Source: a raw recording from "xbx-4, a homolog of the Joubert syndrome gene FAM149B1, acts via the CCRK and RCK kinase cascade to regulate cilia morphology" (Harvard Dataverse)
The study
Xbx-4 is the worm homolog of the Joubert syndrome gene FAM149B1. The authors film GFP-tagged XBX-4 in sensory cilia of live wild-type worms and dyf-18 mutants (DYF-18 is the worm CCRK kinase), in AWA, amphid and phasmid neurons, to make kymographs and measure any particle velocities.

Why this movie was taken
It is one of several wild-type AWA recordings. The deposit includes both recordings used for kymographs and ones filed as not moving or discarded, so movement should not be assumed. The view is a live head at the cilia of the AWA olfactory neuron. Grey is XBX-4::GFP, expressed from a gpa-4-derived AWA promoter (promoter and tag order inferred from the file name); dendrites and tissue autofluorescence may also appear. Single focal plane, one channel (488 nm), 512 x 512 px, 0.133 µm per pixel; 232 frames, 0.301 s apart, 0 to 69.5 s. No stimulus is recorded; age, immobilisation and orientation are unknown. Frames are lightly smoothed, with fixed contrast (gamma 0.6; brightest spots may clip) and no bleach correction. The stack was probably motion-aligned, so shifting black edges and whole-image jumps or rotations may be artefacts.

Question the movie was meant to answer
How is XBX-4::GFP distributed in wild-type AWA cilia, and do any particles move along them, in which direction and how fast?

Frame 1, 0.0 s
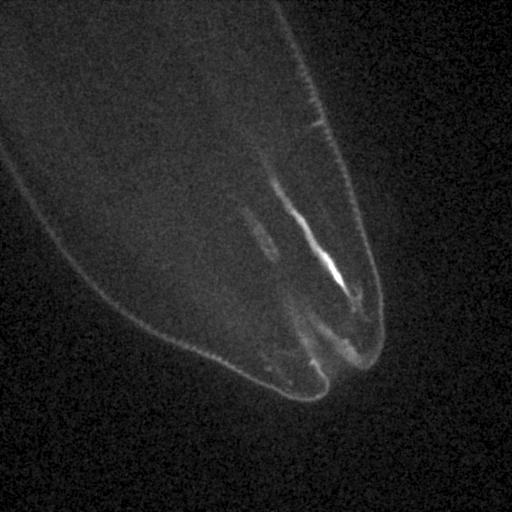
AWA is one of a pair of olfactory neurons that detect attractive odours such as diacetyl. Its dendrite runs to the nose and ends in a branched cilium enveloped by the amphid sheath glial cell. In other worm cilia, kinesin-2 motors carry IFT trains and cargo toward the tip and dynein returns them, while kinases including DYF-18 help regulate this traffic. XBX-4 is the homolog of a Joubert syndrome protein, and the experiment asks where it sits in normal AWA cilia and whether it travels in a directed way or stays in place.

The living head is seen near its midplane, with cuticle outlining the lips around the mouth. One AWA process dominates, filled almost continuously with XBX-4::GFP over roughly 19 µm. The signal rises to its maximum in the last 5 µm or so of the bright stretch, then tapers into a faint forked structure near the nose. The posterior part is probably distal dendrite and the brightest part ciliary base or proximal cilium, but no marker fixes that boundary, and the fork could be fine AWA branches or lip cuticle. The partner AWA is not clearly in focus. The protein is strongly enriched toward the sensory end, without clearly separate particles; one frame cannot reveal transport, and clipping may hide puncta in the brightest stretch.

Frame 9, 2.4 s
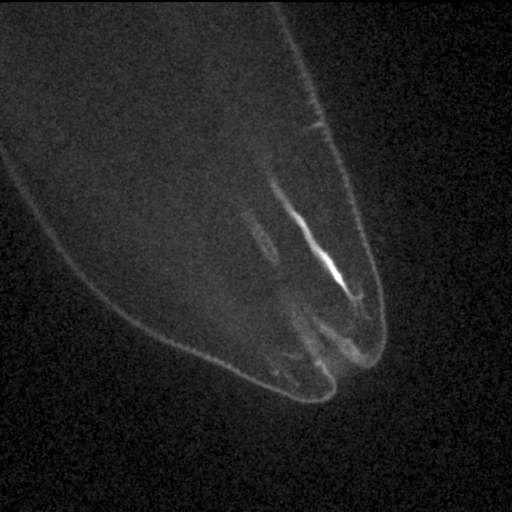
AWA keeps its XBX-4::GFP pool in place over these 2.4 s: the filled process has the same course, and its maximum stays in the last few micrometres before the taper. In other worm cilia, IFT trains move at about 0.5 to 1.3 µm/s, so a train could have covered roughly 1 to 3 µm. No distinct particle does so here, although almost the whole brightest stretch is clipped, so a train inside it would be hidden. The picture fits a largely retained or diffusely exchanging pool, and these frames cannot separate the two.

What moves is the nose. The opposite lip swings about 0.8 µm back toward AWA, while the lip beside AWA hardly shifts, so a local, probably muscle-driven movement that began before the recording is relaxing.

The fine end of AWA is not remodelled meanwhile. A side arm, a thin forward strand of about 2.5 µm and a shorter prong leave the same point throughout, and the faint signal in any one image shows only some of them, as a fork or a hook. The side arm continues the taper, which fits an AWA cilium splitting beyond a single stalk (PMC3965213), though overlap with cuticle remains possible.

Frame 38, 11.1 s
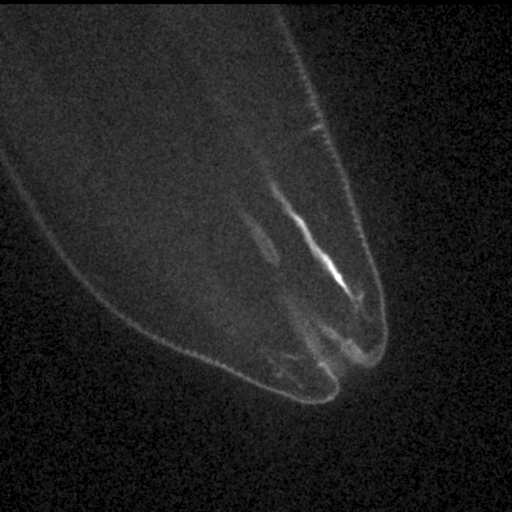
AWA holds XBX-4::GFP in the same distribution for another 8.7 s. The maximum stays just behind the taper, and the slight swellings and bends along the process keep their places. At typical IFT speeds a train would have covered about 4 to 11 µm, enough to cross the brightest stretch, yet no peak shifts progressively toward the nose or the cell body. That strengthens the case for a mostly retained pool, or one whose molecules exchange without changing its shape. Dim particles could still be missed, and the brightest stretch is still largely clipped.

AWA dims by about a tenth, to a similar degree in the dendrite and in the bright stretch, and nothing brightens to match. Bleaching explains such an even loss better than protein leaving.

The fine end keeps its side arm, forward strand and shorter prong at the same junction, so no branch grows or retracts. After finishing its swing by about 7 s, the opposite lip rests, and its filaments keep their arrangement too. The persistent junction fits fine AWA ciliary branches, though cuticle overlap is not excluded.

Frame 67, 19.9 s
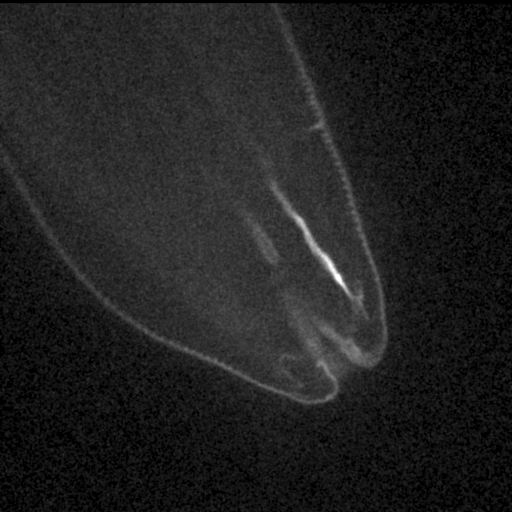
AWA still keeps most of its XBX-4::GFP where it was. Over 8.8 s, long enough for a train at typical IFT speeds to cross the bright stretch, the maximum stays just behind the taper and no peak travels along the process. The stretch keeps dimming by about another tenth without the signal building up elsewhere, which fits bleaching better than export. The brightest zone looks shorter mainly because its rear half drops below the clipping level while the swelling near the taper does not, so the apparent focusing says nothing about XBX-4 moving. Local retention remains likely, although the molecules may still exchange.

Toward the nose, the thin forward strand beyond the fork stands out in this frame, but it has been there all along beside the side arm and the shorter prong. The filaments in the opposite lip, a curved strand and a straighter one, also keep their arrangement, and the lip is at rest. AWA's ending and the structures across the mouth are therefore stable over this interval. The filaments lie roughly where the partner AWA's branched ending would sit on the other side of the head, but autofluorescent cuticle would look similar.

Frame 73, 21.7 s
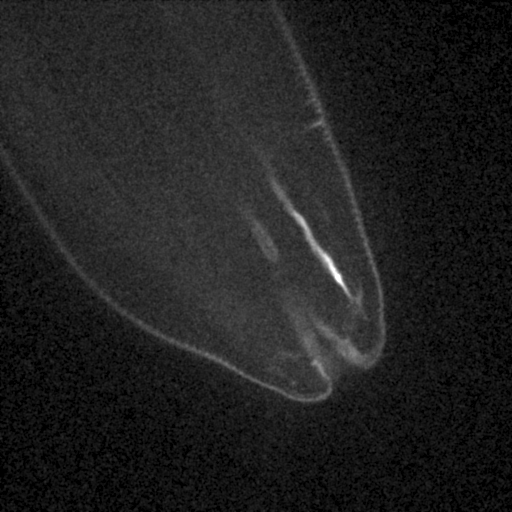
AWA keeps its XBX-4::GFP pool fixed over these 1.8 s. The brightest spot, a small swelling just behind the taper, stays at the same point along the process, where a train at typical IFT speeds would have covered roughly 1 to 2 µm. That spot therefore looks like a retained local concentration rather than a travelling particle, although the interval is short and its molecules could still be exchanging.

The nose becomes active again. From about 21 s the opposite lip swings away from AWA by roughly 0.8 µm, carrying its filaments with it, while the lip beside AWA moves by only about 0.1 µm. The gap at the mouth widens on that side, so this is probably a local muscle-driven movement of the nose rather than a shift of the whole head. AWA's side arm and forward strand keep their junction during the swing; their flicker from image to image is no more than expected of such faint signals, and gives no sign of branches growing or withdrawing. Whether the filaments in the opposite lip are the partner AWA's cilium or cuticle stays unresolved.

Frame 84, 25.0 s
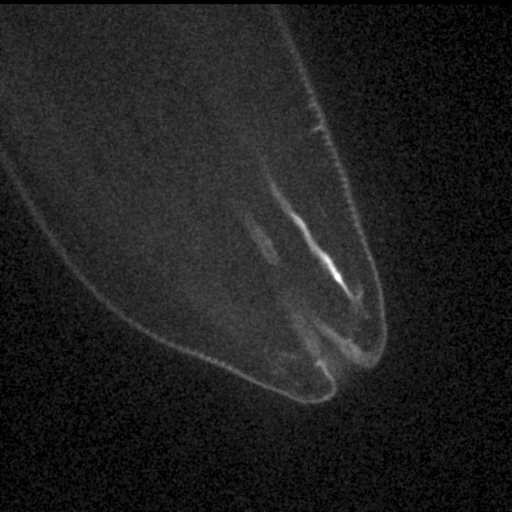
AWA again holds its XBX-4::GFP pool in place. The brightest swelling stays just behind the taper for 3.3 s, while a train at typical IFT speeds would have covered about 1.5 to 4 µm, and no other peak advances or retreats along the process. This adds to the case for local retention, though exchange of molecules or dim cargo remains possible.

The nose completes its swing. The opposite lip reaches about 1.1 µm from its resting place near 22.6 s and returns to within 0.3 µm by 25.0 s, with the side of the head next to AWA nearly still. The whole excursion lasts about 4 s, far slower than sarcomere shortening itself, so probably a sustained contraction of nose or lip muscle that then relaxes. AWA's taper dims briefly at the peak of the swing and recovers, as it would if its tip were carried slightly out of focus. The side arm and strand return unchanged, so the cilium is displaced but not remodelled.

The diffuse rod behind the mouth also persists. It lies on the head's midline and points straight at the mouth opening, which favours the lining of the buccal cavity or anterior pharynx over the partner AWA, whose ending should lie beside the opposite lip.

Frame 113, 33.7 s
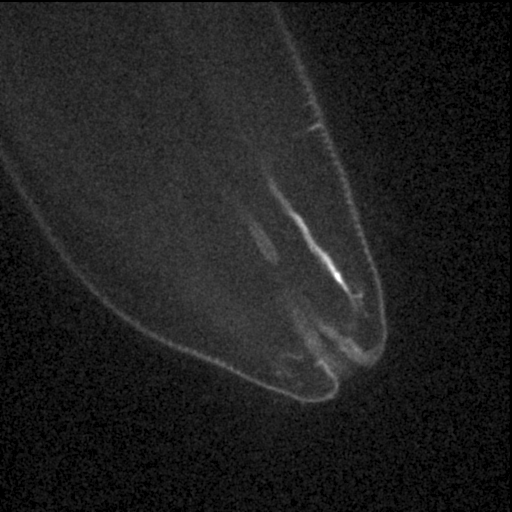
AWA keeps its XBX-4::GFP concentrated at the same site for another 8.7 s: the brightest swelling remains just behind the taper, and the lesser swellings along the process hold their places. A train at typical IFT speeds would have covered about 4 to 11 µm, yet no peak advances or retreats. The swelling now stands out, but mostly because its own signal was clipped earlier while the stretch behind it had already dropped into range. The store at the ciliary base or proximal cilium is therefore a fixed feature that fading unmasks, not one that builds up. Without a photobleaching-recovery test, bound and exchanging molecules look alike.

The lip settles back to rest and stays there. The fine end keeps its side arm of 1 to 2 µm, its forward strand and the shorter prong, all meeting at the same junction, and the filaments in the opposite lip keep their arrangement. Their repeated attachment at one point fits an AWA stalk dividing into branches, and nothing grows or retracts.

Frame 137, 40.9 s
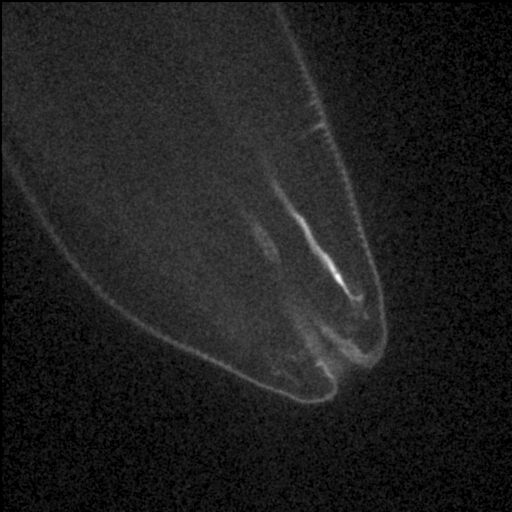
AWA still holds its XBX-4::GFP pool in place. Over 7.2 s the brightest swelling stays just behind the taper and the bends and lesser swellings keep their spacing, whereas a train at typical IFT speeds would have covered about 3.5 to 9.5 µm. The swelling and the stretch behind it both lose about a tenth of their signal, with no gain elsewhere along AWA. Now that little of the swelling is clipped, this equal loss argues for bleaching over release of the store, although exchange between bound and free molecules would be invisible here.

The fine end looks like a smooth hook in this frame, but the forward strand and shorter prong are still present beside the side arm. AWA's ending is therefore stable, not being rebuilt. The opposite lip rests until the last half second, when it starts a small shift of about 0.2 µm.

The rod behind the mouth keeps its shape and its place on the midline, as expected of a fixed lining of the buccal cavity or anterior pharynx. The short line running inward from the cuticle persists throughout, so it is probably a fixed body-wall feature of unknown identity.

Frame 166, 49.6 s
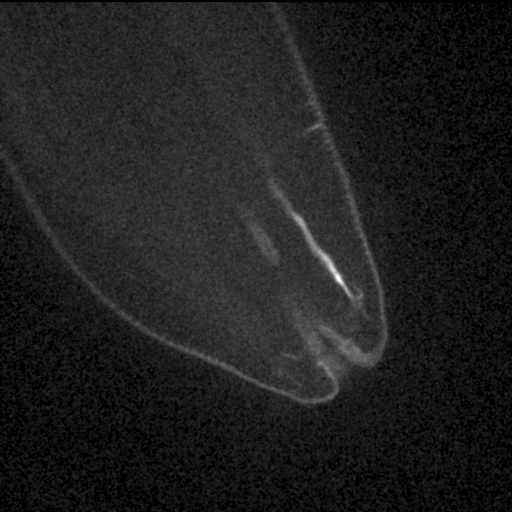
AWA still holds XBX-4::GFP in the same place. The brightest swelling stays just behind the taper for 8.7 s, while a train at typical IFT speeds would have covered about 4 to 11 µm, and the lesser swellings and bends behind it keep their order and spacing. After nearly 50 s, a standing concentration explains the pattern better than a procession of large particles, though small or dim cargo could pass unseen. The dendrite dims slightly again. If bleaching is the cause, it says little about turnover, because illumination would bleach arriving dendritic protein as well as resident molecules.

The opposite lip makes one small excursion, about 0.25 µm near 41.5 s, and is back at rest within about 2 s. The fine end holds the same side arm, strand and prong at one junction, and the filaments in the opposite lip and the rod behind the mouth also keep their form. With the nose this still and every structure unchanged, AWA's ending shows no remodelling on this time scale.

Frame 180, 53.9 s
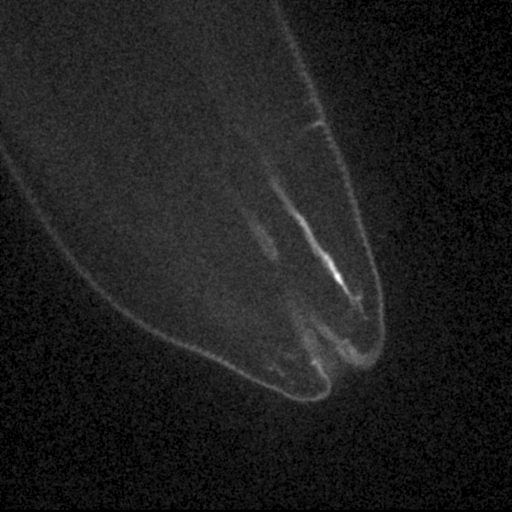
AWA keeps its XBX-4::GFP store just behind the taper for another 4.3 s, long enough for a train at typical IFT speeds to cover about 2 to 5.5 µm. The brightest swelling does not advance or retreat, and no separate peak leaves it. The dendrite, the stretch behind the swelling and the swelling itself hold nearly the same brightness relative to one another, so nothing is being redistributed along AWA.

The nose is quiet until about 53 s, when the opposite lip again swings away from AWA, reaching about 0.9 µm by this frame. The lip beside AWA moves by little more than 0.1 µm. This repeats the movement seen at 21 to 25 s, so the same nose or lip muscles probably contract again.

The thin strand running nearly 3 µm toward the nose is clear here, but it and the side arm have left the same junction all along. AWA may therefore have at least two fine terminal branches, though cuticle overlap remains possible, especially for the strand.

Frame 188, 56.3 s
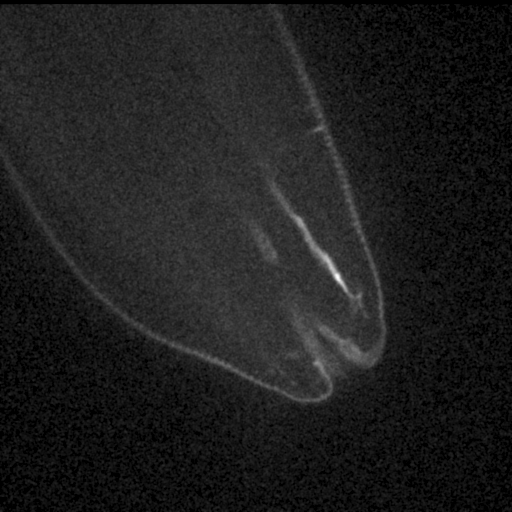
AWA keeps its XBX-4::GFP store in place for another 2.4 s: the brightest swelling stays just behind the taper, where a train at typical IFT speeds would have covered about 1 to 3 µm. No peak moves along the process or out toward the nose. The dendrite farther back dims by up to about a tenth, more than the swelling does, with no gain anywhere else.

The opposite lip reaches its farthest point, about 1.2 µm from rest, near 54.6 s and is already halfway back by this frame. Because the dendrite dims while the nose is moving, a slight change of focus explains the dimming better than release or transport.

At the fine end, the side arm and the forward strand stay visible together, diverging from the same junction and changing mainly in angle as the nose moves. Neither lengthens. Two fine AWA branches remain a reasonable reading, but cuticle overlap is possible for both, more so for the strand.

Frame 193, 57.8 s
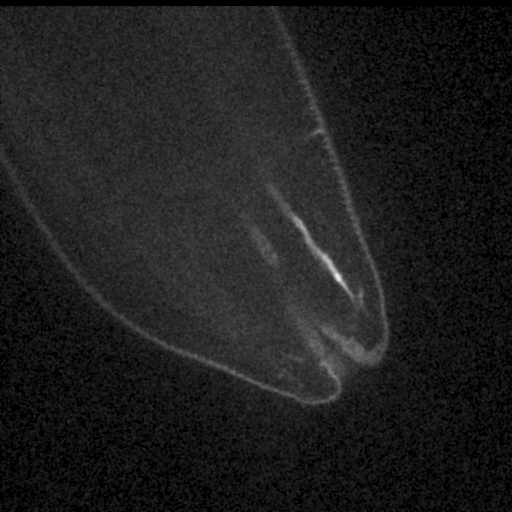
AWA still retains its XBX-4::GFP store at the same point. Over 1.5 s, when a train at typical IFT speeds would cover about 0.7 to 2 µm, the brightest swelling stays just behind the taper and no separate peak leaves it. The interval is too short to add much against transport of dim cargo.

The nose finishes its return stroke. The opposite lip swings back by about 0.8 µm relative to AWA and passes its resting place by about 0.2 µm, as contracted muscle relaxes or its antagonists pull, while the cuticle beside AWA shifts much less. Because the lip and AWA move by different amounts, whole-image alignment alone cannot explain this.

The far end of the dendrite dims by about a quarter as this happens, so AWA is probably tilted partly out of focus, not losing protein. At the fine end the side arm stands more upright and the forward strand is a little fainter, with the junction in place. That is a new tilt of the same structures; neither retracts.

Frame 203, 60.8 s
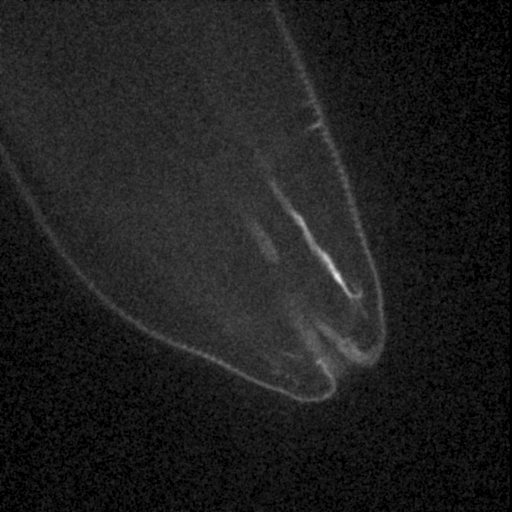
AWA keeps its XBX-4::GFP store just behind the taper for another 3.0 s, while a train at typical IFT speeds would have covered about 1.5 to 4 µm. The brightest swelling keeps its contrast with the stretch behind it, and no peak leaves it toward the nose or the cell body, so retention remains the better reading and dim cargo is still not excluded.

The far dendrite, which had dimmed by about a quarter during the nose movement, regains nearly all of that signal. Bleached or exported protein could not return so fast and in place, so the dip was a focus change caused by the moving nose. The opposite lip drifts back through rest and about 0.2 µm to the other side, settling after its overshoot.

The side arm relaxes from upright to its usual rounded hook over about 2 s, still continuous with the taper, and the forward strand is still present beyond it. AWA's ending thus recovers its earlier form with the nose, as a displaced but stable structure would.

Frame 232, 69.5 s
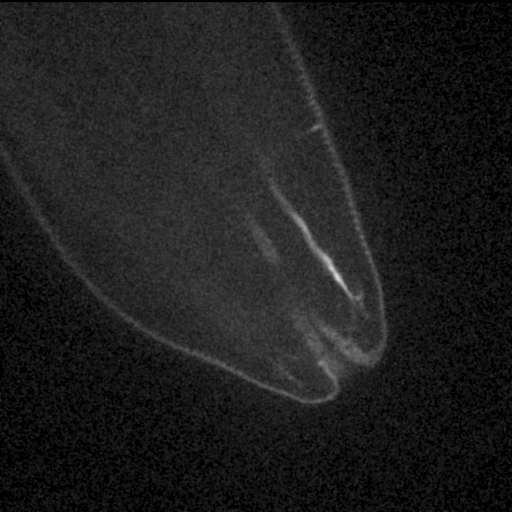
AWA ends the recording with its XBX-4::GFP store where it began. Over these 8.7 s the brightest swelling stays just behind the taper and the bends behind it keep their order, although a train at typical IFT speeds would have covered about 4 to 11 µm. Across nearly 70 s the swelling stays within about 0.1 µm of one spot and no particle can be followed in either direction, so the recording supports no velocity. A steady stream of bright cargo along the dendrite or bright stretch is unlikely, whereas dim cargo, or any in the short taper, could escape notice. A retained or locally exchanging pool at the ciliary base or proximal cilium is the best reading.

The nose is at rest from about 63 s, and the side arm, forward strand and shorter prong keep their places. Since the start the AWA process has lost around 40% of its signal, but the side arm has lost only about a tenth and the end of the strand almost nothing, much like the cuticle. If both were simply filled with the same XBX-4::GFP they should have bleached as fast. The strand is therefore more likely autofluorescent cuticle than AWA, and the side arm could be cuticle, a mixture, or a branch fed with fresh protein.

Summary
AWA detects attractive odours through a branched cilium at the end of its dendrite. Kinesin-2 and dynein carry IFT trains along worm cilia, under kinases that include DYF-18; in AWA itself, IFT has been seen in the single ciliary stalk and very rarely in the thin branches (PMC11593760). Here AWA keeps XBX-4::GFP as a nearly continuous pool over about 19 µm from 0 to 69.5 s. It is richest in the last 5 µm or so before the process tapers, probably ciliary base or proximal cilium, with a compact swelling that stays within about 0.1 µm of one spot. The swelling emerges as fading ends the clipping; from about 33 to 68 s it stays roughly 1.5 times as bright as the stretch behind it. AWA loses around 40% of its signal, evenly along its length, so bleaching is the likely cause.

The head is not quite still. The opposite lip swings about 1.1 µm away from AWA near 22.6 and 54.6 s, each time for about 4 s, and a similar swing is ending at 0 s. AWA's fine end keeps the same side arm, forward strand and short prong throughout; the forks and hooks of single frames are incomplete views of them, apart from a slight tilt as the nose moves.

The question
This movie answers the distribution partly. XBX-4::GFP fills the distal AWA process, peaks just behind the taper and is faint in the fine end, as 0.0, 19.9, 40.9, 56.3 and 69.5 s all show. Without a ciliary marker, dendrite, base and cilium cannot be assigned. In another wild-type recording of the set, a bright curved stalk splits into plainly labelled branches, so branches can hold XBX-4 and most may lie outside this focal plane.

On movement, no particle can be followed in either direction when all 232 frames are laid out along AWA, so no direction or speed can be given. Single particles adding a fifth or more to the local signal would have been noticed in the dendrite and bright stretch; those adding a tenth would often be missed, and the taper is too short and steep to test. In the other recording, faint slanted tracks run along the stalk toward the branches at roughly 0.6 µm/s. Wild-type AWA can thus probably move XBX-4, and its absence here may reflect a stalk that is clipped early or barely in view.

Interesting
First, XBX-4::GFP falls steeply at the taper. AWA may retain it near the ciliary base or proximal cilium, but a narrower process holds less protein anyway. I am moderately sure of the enrichment and unsure of retention. Co-imaging transition-zone and membrane markers would locate the drop, and photobleaching recovery would measure exchange.

Second, the fine structures bleach unlike AWA. While AWA loses around 40%, the side arm loses about a tenth, the end of the forward strand almost nothing, and the filaments in the opposite lip about a fifth, all close to the cuticle's loss of about a sixth. The strand is probably cuticle autofluorescence; the side arm is uncertain, and could be an AWA branch fed with fresh protein. The opposite filaments sit where the partner AWA's branches should, so they are undecided too. The same views in worms lacking GFP, and z-stacks with an AWA membrane marker, would test this.

Third, the nose moves on one side while AWA's side is nearly still, with the peaks of the two full swings 32 s apart. During the second, the far dendrite dims by about a quarter and recovers, showing how movement can mimic protein loss. A residual contraction of nose or lip muscle is likely, but my confidence in the cause is low. Calcium imaging in those muscles, or stronger paralysis, would test it.

